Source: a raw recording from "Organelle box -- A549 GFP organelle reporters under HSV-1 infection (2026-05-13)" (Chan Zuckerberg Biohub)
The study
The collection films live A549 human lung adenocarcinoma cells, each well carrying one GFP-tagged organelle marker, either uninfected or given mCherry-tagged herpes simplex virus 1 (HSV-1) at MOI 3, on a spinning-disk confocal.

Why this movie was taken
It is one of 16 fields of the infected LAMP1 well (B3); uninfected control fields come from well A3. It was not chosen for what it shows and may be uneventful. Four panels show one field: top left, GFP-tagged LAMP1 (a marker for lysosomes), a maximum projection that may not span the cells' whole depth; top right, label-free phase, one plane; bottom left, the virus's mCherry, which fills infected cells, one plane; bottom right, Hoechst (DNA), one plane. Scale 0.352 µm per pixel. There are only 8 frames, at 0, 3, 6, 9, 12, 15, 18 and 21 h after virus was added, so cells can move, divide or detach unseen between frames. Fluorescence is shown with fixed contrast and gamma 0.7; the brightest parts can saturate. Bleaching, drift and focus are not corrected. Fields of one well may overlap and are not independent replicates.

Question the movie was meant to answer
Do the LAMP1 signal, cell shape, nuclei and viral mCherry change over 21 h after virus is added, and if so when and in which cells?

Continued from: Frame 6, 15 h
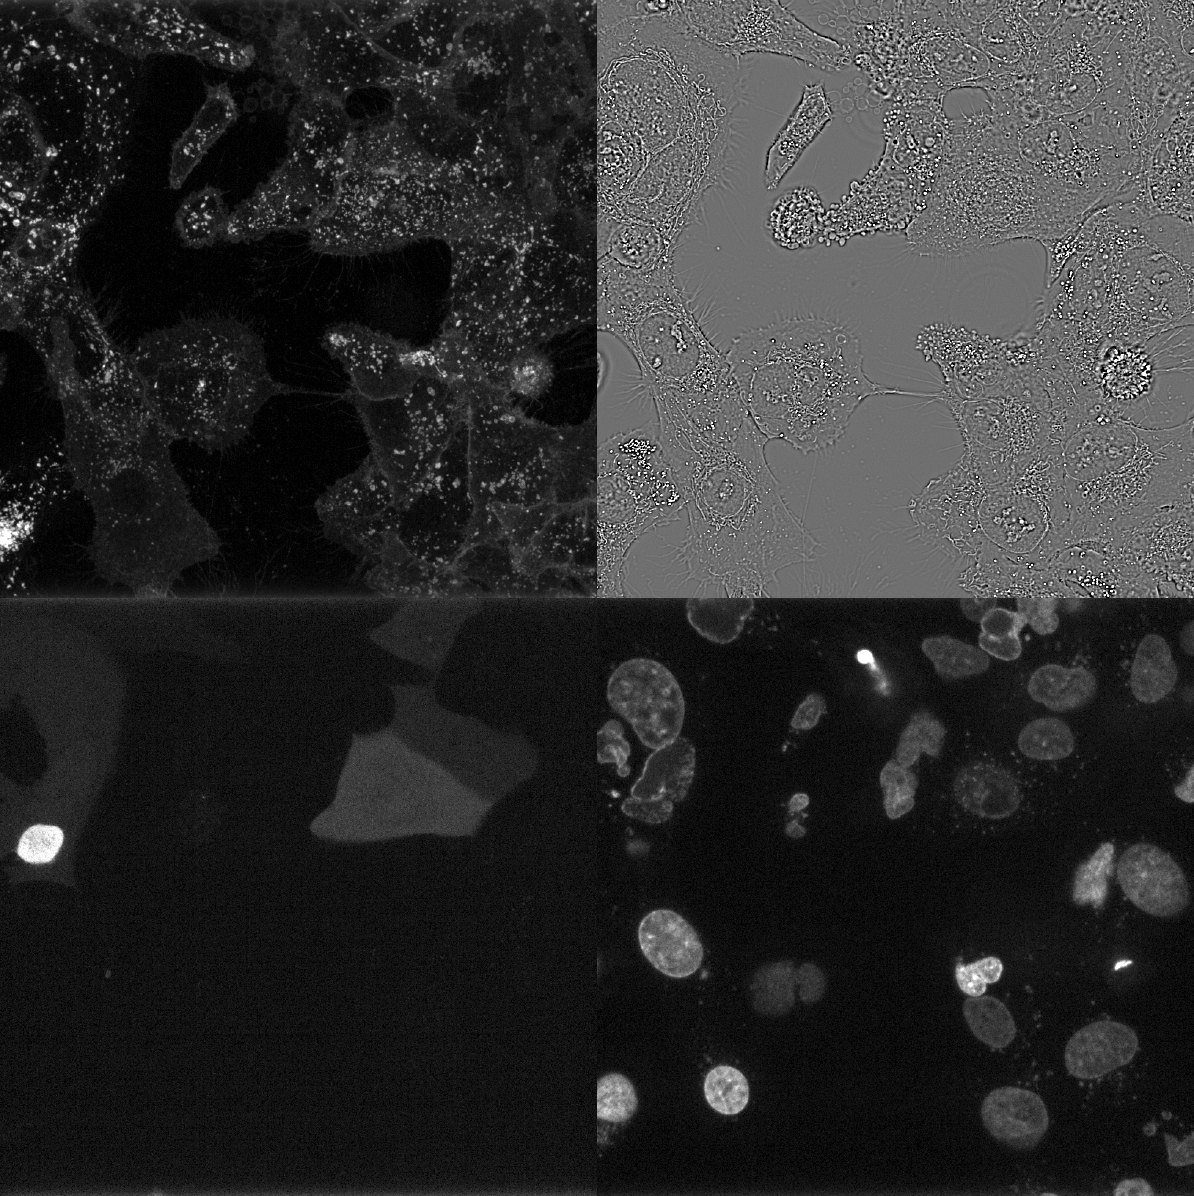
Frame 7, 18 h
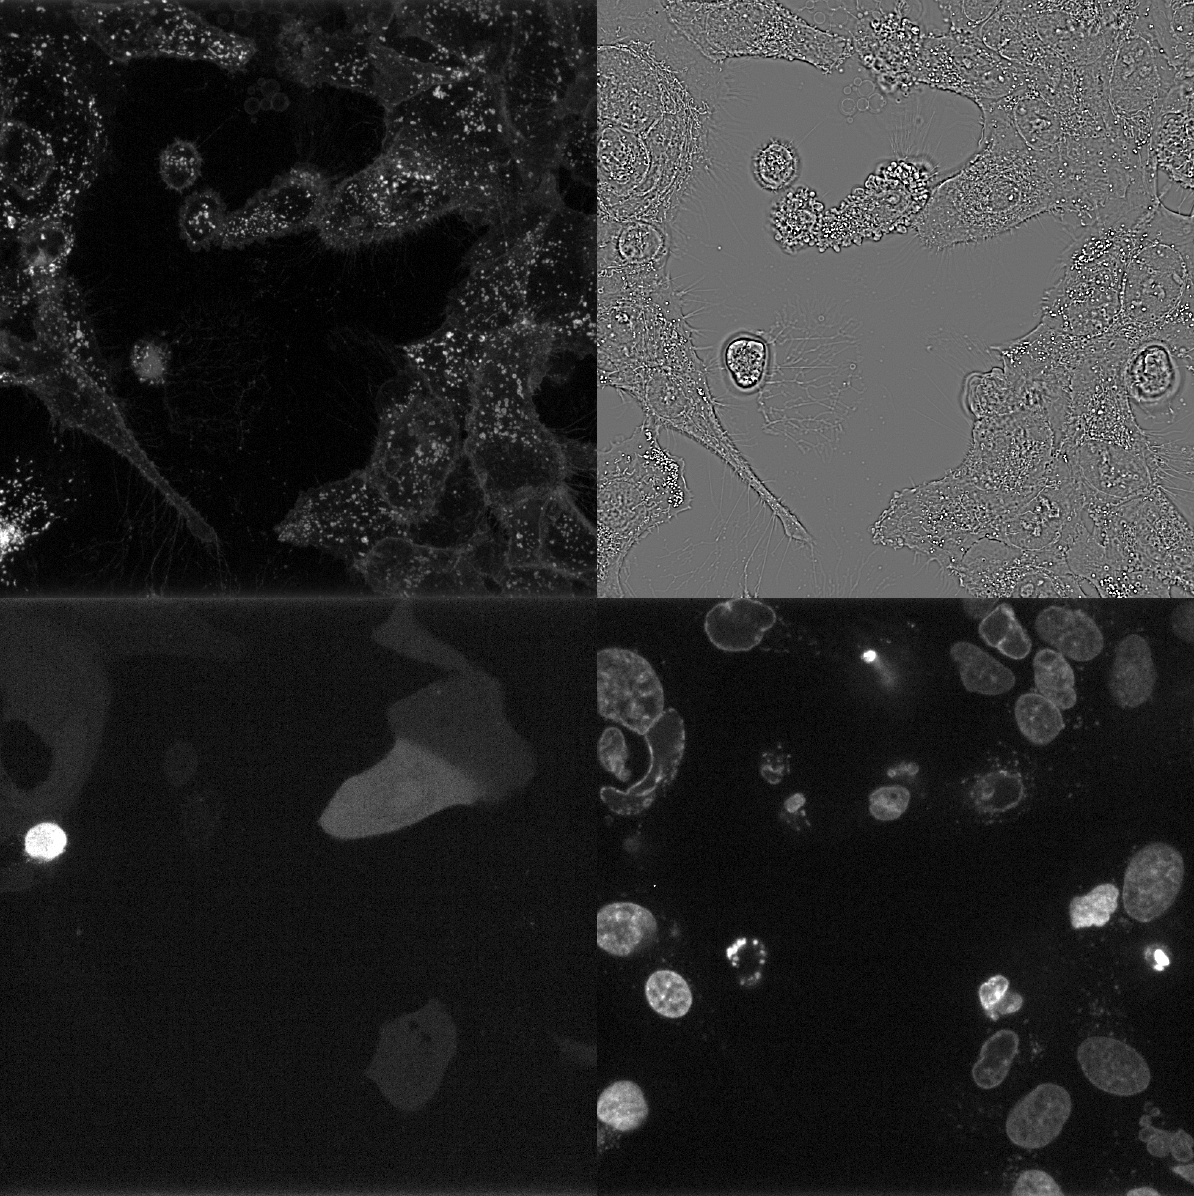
Infection is appearing in more cells, now away from the central cluster. A lower-right cell that was mCherry-negative at 15 h shows faint mCherry, and its textured nucleus has become indented with a clearer chromatin rim, fitting early replication-compartment growth. A cell at the right margin has also switched on, and the lower-left spindle cell is barely above background. In the brighter central cell, chromatin has thinned further to a ring, and its area has fallen by about a quarter, so its contraction has resumed. The area between the central and upper cells remains mCherry-positive with textured nuclei.

A second spindle cell, beside the already rounded narrow cell, has now rounded up as well: its nucleus is breaking into pieces and faint mCherry has appeared.

Death still does not track mCherry. A broad, spread mCherry-negative cell in the gap has collapsed into a small round body, leaving branching retraction fibres; its dim, lobed nucleus has become a ring of condensed beads, suggesting apoptosis. Undetected infection could be the trigger.

In the upper-left mCherry area, the hollow nucleus now curves around the enclosed mCherry-negative compartment and its nucleus, suggesting cell-in-cell engulfment or overlap. LAMP1 remains punctate in surviving infected cells.

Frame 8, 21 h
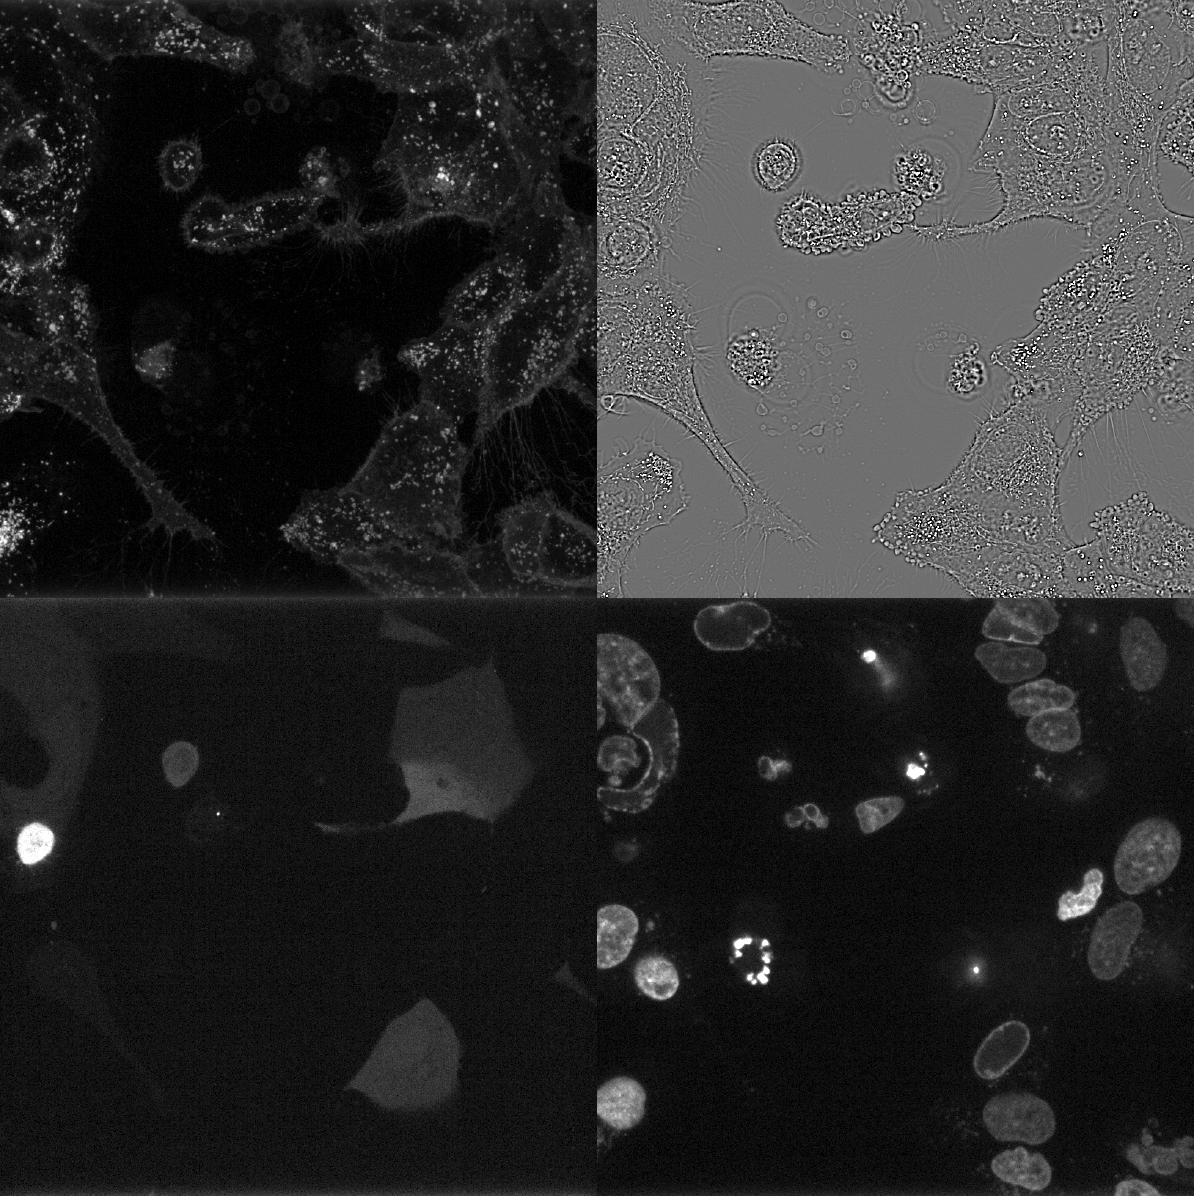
Infection is now advancing in recently positive cells while more of the sheet dies. In the lower-right infected cell, mCherry has risen and chromatin has gone from an indented, textured pattern to a thin rim around a dim interior in about 3 h, fitting rapid replication-compartment expansion. The lower-left spindle cell is now clearly, though faintly, mCherry-positive; its nucleus already had dim patches before, so only a slight new rim hints at remodelling.

The central cell has retracted against its neighbour to about half its area at 18 h or less, leaving a long tail. Its DNA ring is gone from the plane, leaving only haze, so DNA loss or displacement is possible. Lysosomes cluster here over Hoechst puncta, favouring dye in acidic organelles.

The collapsed gap cell now has coarser DNA beads and a ballooned membrane, with vesicles replacing its retraction fibres, suggesting secondary membrane failure. Two more mCherry-negative cells have become granular bodies with condensed DNA. The second spindle cell, rounded by 18 h, has brightened strongly despite its fragmented nucleus, while the narrow cell beside it stays faint. LAMP1 remains punctate in surviving infected cells, with no shared shift over 21 h.

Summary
HSV-1 delivers its genome to the nucleus, where viral genes are expressed and DNA replicated; other work shows that expanding replication compartments push host chromatin to the nuclear edge (PMC6832731). Here A549 cells showed no mCherry at 0 or 3 h. One upper-left area, containing two nuclei, became positive by 6 h. A narrow, vacuolated neighbour and a cell at the upper-left margin followed faintly at 9 h, central and upper cells at 12 h, and the area between them by 15 h. Lower-right and right-margin cells and a rounding second spindle cell switched on at 18 h. A lower-left spindle cell was barely detectable at 18 h and clear at 21 h.

Meanwhile the sheet advanced into gaps early on, but local gaps opened at 6 h and net cover then fell, from about 93% of the field at 9 h to 83% at 12 h and 58% at 21 h. Three uninfected fields gained cover over 21 h. Several dying cells lacked visible mCherry.

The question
The movie answers partly. mCherry changed clearly but asynchronously, with onsets first seen from 6 to 18 h, and many cells stayed negative; spread in onset between cells is known for HSV-1 (PMC5671993). Nuclei changed in several positive cells: the first rimmed nuclei appeared at 6 h, the upper one hollowed by 12–15 h, and the lower-right one by 21 h. Three uninfected fields showed no mCherry, and no comparable hollow nuclei at 21 h. Cell shape changed through stepwise contraction of the central cell (12–21 h) and widespread rounding and gap opening (12–21 h), including in mCherry-negative cells.

LAMP1 stayed punctate in surviving infected cells. Its mean brightness in cell-covered area fell by about 46% over 21 h, but uninfected fields lost about 30–40% and another infected field 28%, so most of the loss is not specific to infection. The first infected cell's lysosomes gathered until 6 h and scattered by 9 h; the order resembles that reported in infected fibroblasts (PMC7948757), but gathering had begun by 0 h and others did not follow it together. Three-hour gaps, single planes and one well per condition prevent firm timing, lineage or attribution to virus.

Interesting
1. One infected cell may enclose another cell. From 12 h an mCherry-negative compartment with its own nucleus lies within the upper-left mCherry area, and from 18 h the hollow host nucleus curves around it. This could be engulfment or overlap; moderate confidence. Membrane-labelled z-stacks would distinguish them.

2. Nuclear remodelling may precede visible mCherry. The narrow cell had a rimmed nucleus at 6 h but no detectable mCherry until 9 h, and the upper-left margin cell had a hollow, rimmed nucleus by 15 h with mCherry that stayed barely visible. The reporter may lag replication or be weak in thin cells, and shrinkage could itself condense chromatin; moderate confidence. ICP4 and ICP8 staining with frequent imaging would test this.

3. mCherry brightness and death are uncoupled. The compact upper-left body became the brightest object with little in-plane DNA, while a gap cell and an upper-edge cell without visible mCherry formed condensed DNA by 15–18 h. Reporter could concentrate in rounded or engulfed bodies, and early infection or bystander death could kill negative cells; control fields also contain occasional condensed, granular bodies. I am confident of the mismatch, not its cause. Caspase reporters, viral antigen staining and UV-inactivated virus would help.

